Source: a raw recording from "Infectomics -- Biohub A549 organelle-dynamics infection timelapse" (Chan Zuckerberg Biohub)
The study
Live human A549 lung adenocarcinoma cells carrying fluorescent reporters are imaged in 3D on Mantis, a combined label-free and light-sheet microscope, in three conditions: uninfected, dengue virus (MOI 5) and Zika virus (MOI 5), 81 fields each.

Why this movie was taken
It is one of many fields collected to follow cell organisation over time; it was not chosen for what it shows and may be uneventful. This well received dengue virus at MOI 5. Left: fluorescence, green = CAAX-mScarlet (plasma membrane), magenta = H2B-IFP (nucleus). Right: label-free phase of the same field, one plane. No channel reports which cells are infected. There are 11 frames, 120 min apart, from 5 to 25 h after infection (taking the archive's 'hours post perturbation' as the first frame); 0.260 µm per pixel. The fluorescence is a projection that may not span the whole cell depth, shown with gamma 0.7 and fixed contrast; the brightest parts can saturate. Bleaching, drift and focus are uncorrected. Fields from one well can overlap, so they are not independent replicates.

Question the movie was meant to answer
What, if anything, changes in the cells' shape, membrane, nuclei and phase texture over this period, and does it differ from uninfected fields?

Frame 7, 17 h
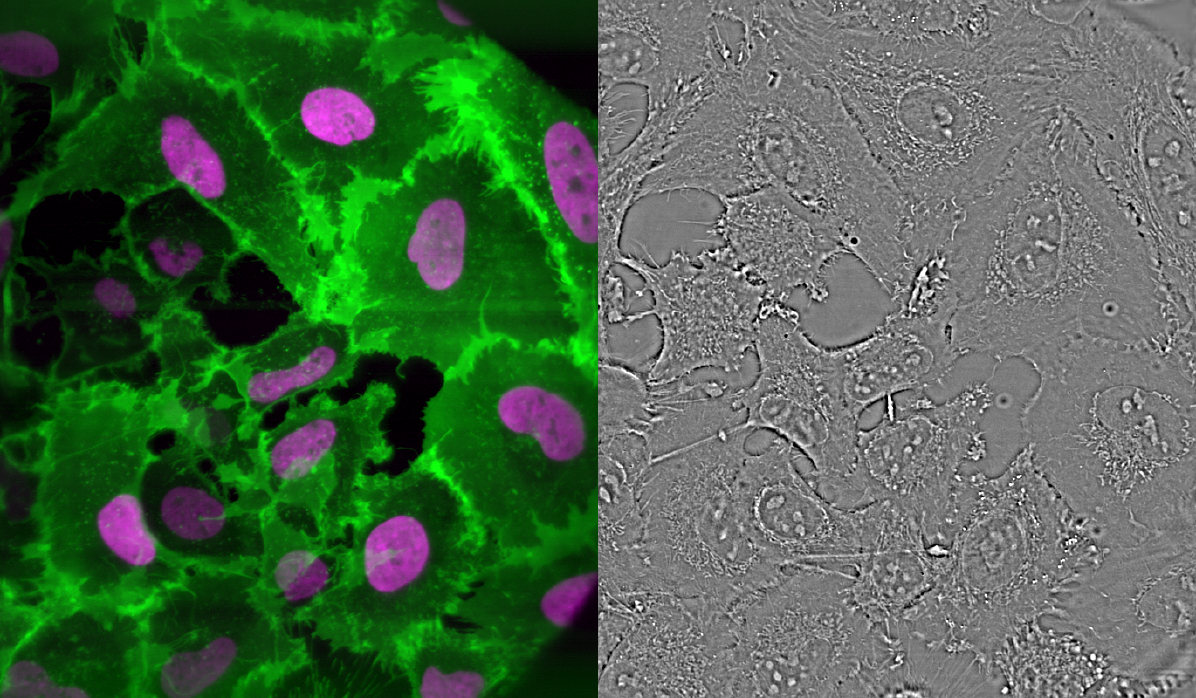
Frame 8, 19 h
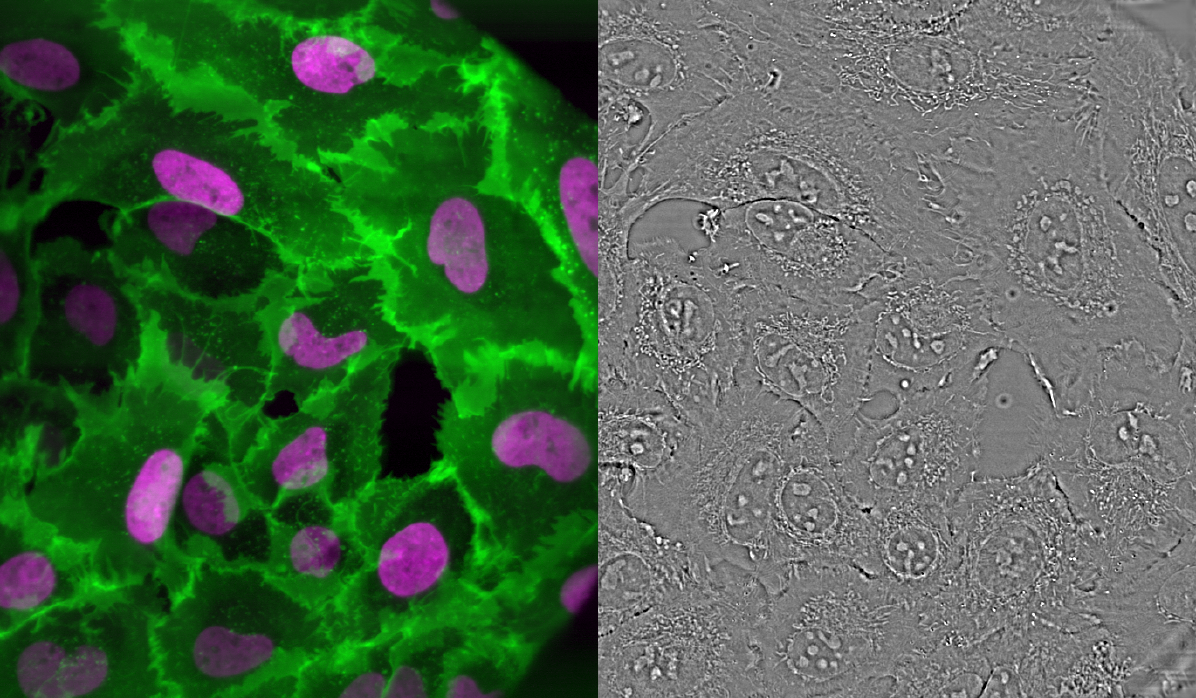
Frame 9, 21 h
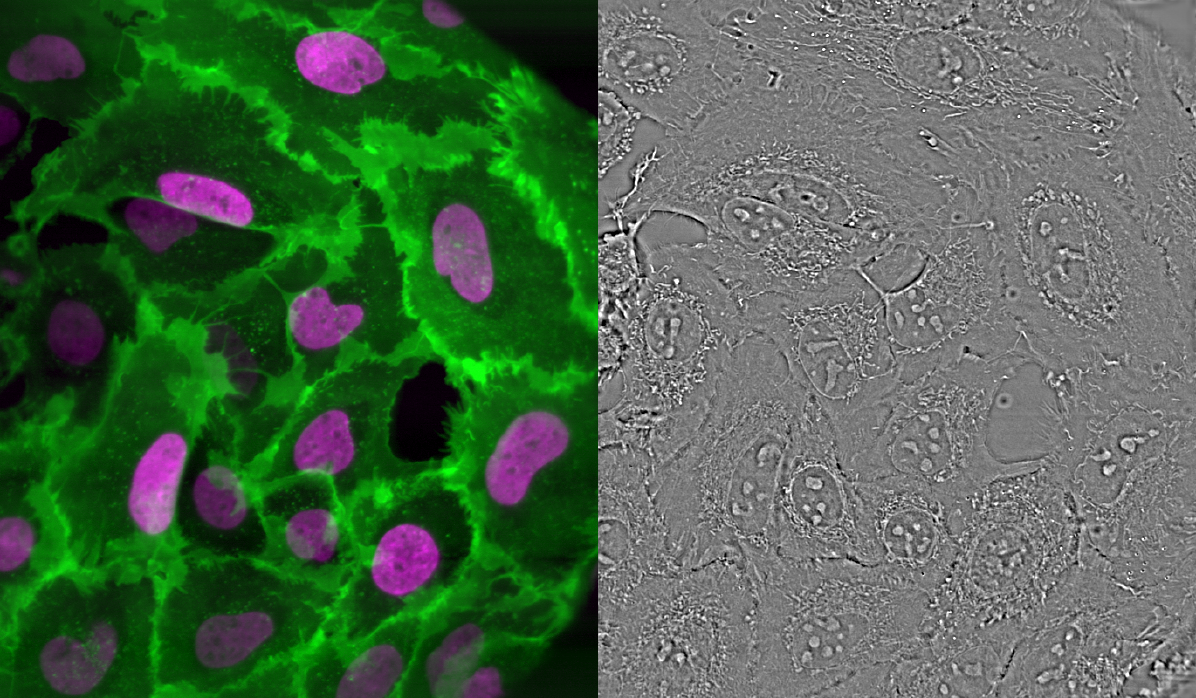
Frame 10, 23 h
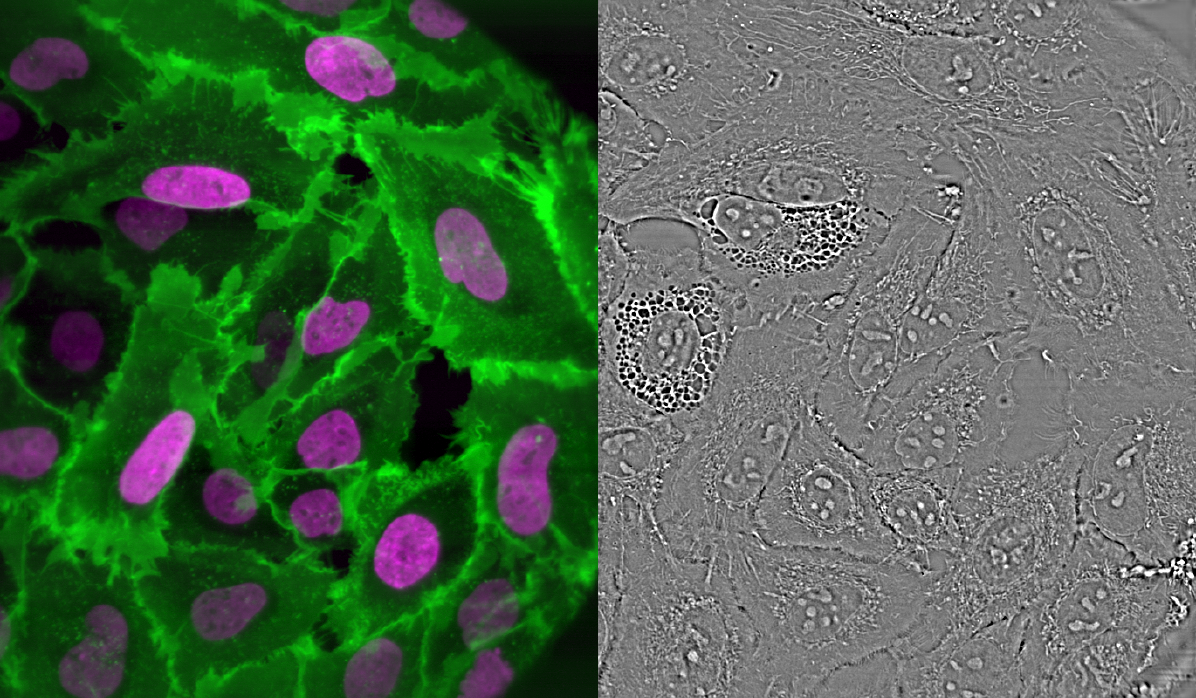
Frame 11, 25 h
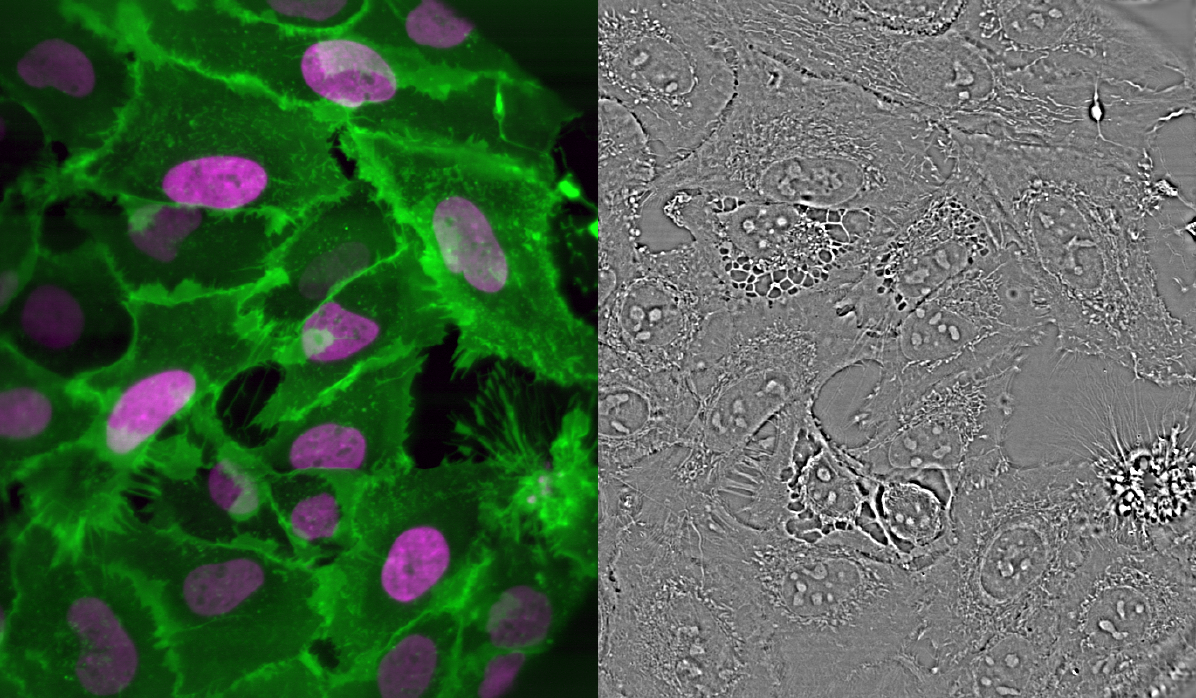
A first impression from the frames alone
Two likely sister cells fill with honeycomb vacuoles within one interval, and one clears within the next. Frames: both cells have ordinary fine granules at 21 h. At 23 h their perinuclear cytoplasm is packed with phase compartments of roughly 1-3 µm, with the nucleoli still visible. At 25 h the lower cell looks granular again, while the upper one keeps larger, angular compartments. Known: ER-derived vacuoles occur with Zika in other work (PMC6971992); osmotic, ionic or endolysosomal stress can also cause reversible vacuoles. Inference: near-simultaneous onset and fast loss suggest a switch-like, reversible swelling rather than one-way death. The summary reports no such foam in three uninfected fields or two other dengue fields, so a change affecting the whole well is unlikely. Infection is unmarked, and identities are matched across two-hour gaps.

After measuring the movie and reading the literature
Dengue-well cells turn foamy; two recover
In a dengue-treated well a few lung cells fill with bubbles about a day after infection, and two of the three that could be followed looked normal again two hours later; whether dengue causes this is untested.

What cannot be tested comes first: no channel marks infection or the swollen organelle, only one phase plane is shown, frames are two hours apart, and each condition is one well. Cause and mechanism are therefore open.

What is seen is clear. Two neighbouring cells have granular cytoplasm at 21 h. At 23 h both are packed with bubbles with dark cores of 1-2 µm around an intact nucleus. At 25 h one is granular again and the other keeps fewer, larger compartments. Around the lower nucleus phase SD goes 37.9, 62.1, 34.5. It is the same cell: dim H2B, nuclear size and neighbours match. They are probably sisters, but the track has gaps.

Three more cells in the field have vacuoles or spaces at 25 h. Both other dengue fields I opened contain vacuolated cells, and in 5003 a cell with a hooked nucleus has clefts at 21 h, large polygons at 23 h and granules at 25 h. In all I count about 10 cells, of which only three could be followed onward: two of three recovered. For fine honeycomb alone it is one of two. The first reader reports two dengue fields without foam, which I did not open, so the field count may be three of five. Late frames of two uninfected fields show none. A Zika field has larger, persisting compartments.

Some measurements do not help. Automatic texture scores lean towards dengue (26/104 v 7/77 nuclei) but overlap control fields, and the 5003 cell scores below the top control nuclei. The compartment detector does not separate 5003 from controls. The foam calls outside the main movie are thus unblinded eye judgements.

Could the display have made it? The phase is a single plane, not a projection or average, so foam is not a projection effect; drift is at most 2 px and adjacent cells are unchanged. Clearance could in part be vacuoles leaving the plane, though granules and nucleoli stay in focus. The fluorescence is a projection, so absence of membrane rims is weak evidence. Excerpting 11 two-hour frames means abruptness is not shown; raised texture and clefts at 21 h speak against a switch.

Nearest known work opened: a review of Zika, where ER-derived vacuoles lead to paraptosis-like death. Reversible vacuoles are known after PIKfyve/p38 inhibitor washout. What is left as new is recovery in two of three followed cells of a dengue well. The primary Zika paper was not readable. Best reading: a new case of a known kind, dengue causation about even.

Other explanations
1) Well-specific osmotic, light or temperature event near 22 h, about 25%: fits one well and 23-25 h clustering; against, few cells respond and onset is staggered.
2) Ordinary A549 stress vacuolation unrelated to virus, about 20%: not seen in late frames of 2 control fields, but rare events could be missed.
3) Focus plane: unlikely for onset (<5%), since nucleoli stay sharp; about 10-15% for clearance, since only one plane is available, though granules and nucleoli are in focus at 25 h.
4) Cell replacement, <5% for the measured lower cell; somewhat higher for the 5003 cell, matched by eye only.
5) Same cells counted twice through field overlap: not formally tested.
6) Large irregular spaces lie between or beneath cells: possible for the main lower pair and the Zika cell, which would reduce the count of 10.
(Rivals 1-2 compete over cause; 3-6 over what is seen.)

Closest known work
Nearest opened: PMC6971992 (passages), review: Zika-infected cells form extensive ER-derived vacuoles by time-lapse and EM, ending in paraptosis-like death. Same: vacuole-filled cytoplasm in a flavivirus. Differs: Zika, ends in death. Left as new: loss of vacuoles in 2 of 3 followed cells of a dengue well, cause untested.
PMC10803372 (passages): PIKfyve/p38-inhibitor vacuoles are reversible, most cells normal within 8 h of washout; drug, no virus.
PMC8121593 (passages): dengue co-culture, 82.5% v 24.1% vacuolated monocytes at 24 h; fixed, no reversal.
PMC7508361 (passages) and PMC9555206 (passages): Zika vacuoles in myoblasts and neural progenitors; passages read show no reversal.
PMC11496782 (passages): label-free live Japanese encephalitis virus in Vero; no reversible foam in passages read.
PMC5470047 (Monel 2017): tried, not available; it could already report dengue or reversal. PMC9640912 (live dengue/ER reporter): abstract only.

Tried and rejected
Measurements against or not supporting the reading:
- Perinuclear dark fraction >=0.06 at 23-25 h (nuclei pooled over two frames): dengue 9/37, 11/36, 6/31; uninfected 2/50, 5/27; Zika 21/43. Pooled 26/104 v 7/77, but 5003 (19%) equals one control (19%), and rounded or piled cells score high everywhere.
- The 5003 reversing cell scores only 0.078, below the top control nuclei (0.117, 0.112).
- Closed-compartment clusters: main 20, but 5003 only 4 at its foam frame, equal to control maxima of 4; 5004 reaches 8, and its 8 at 23 h is at a bright rounded object, not foam.
- Phase contrast rises late everywhere: median perinuclear SD 27.5 to 31.0 in main, 28.2 to 31.2 and 28.4 to 31.5 in controls. This is far less than the lower cell's rise to 62, which then fell.
- CAAX rims: correlation within +/-0.18 at all shifts, registration check weak, no positive control; inconclusive.
- Foam scored by eye and unblinded. 'Only dim cells foam' dropped: one foamy 5004 cell has bright H2B. A check failed on an argument; rerun in a check.
Correction to my first version: opening two foamy dengue fields does not contradict the first reader's two negative ones, which may be different fields.

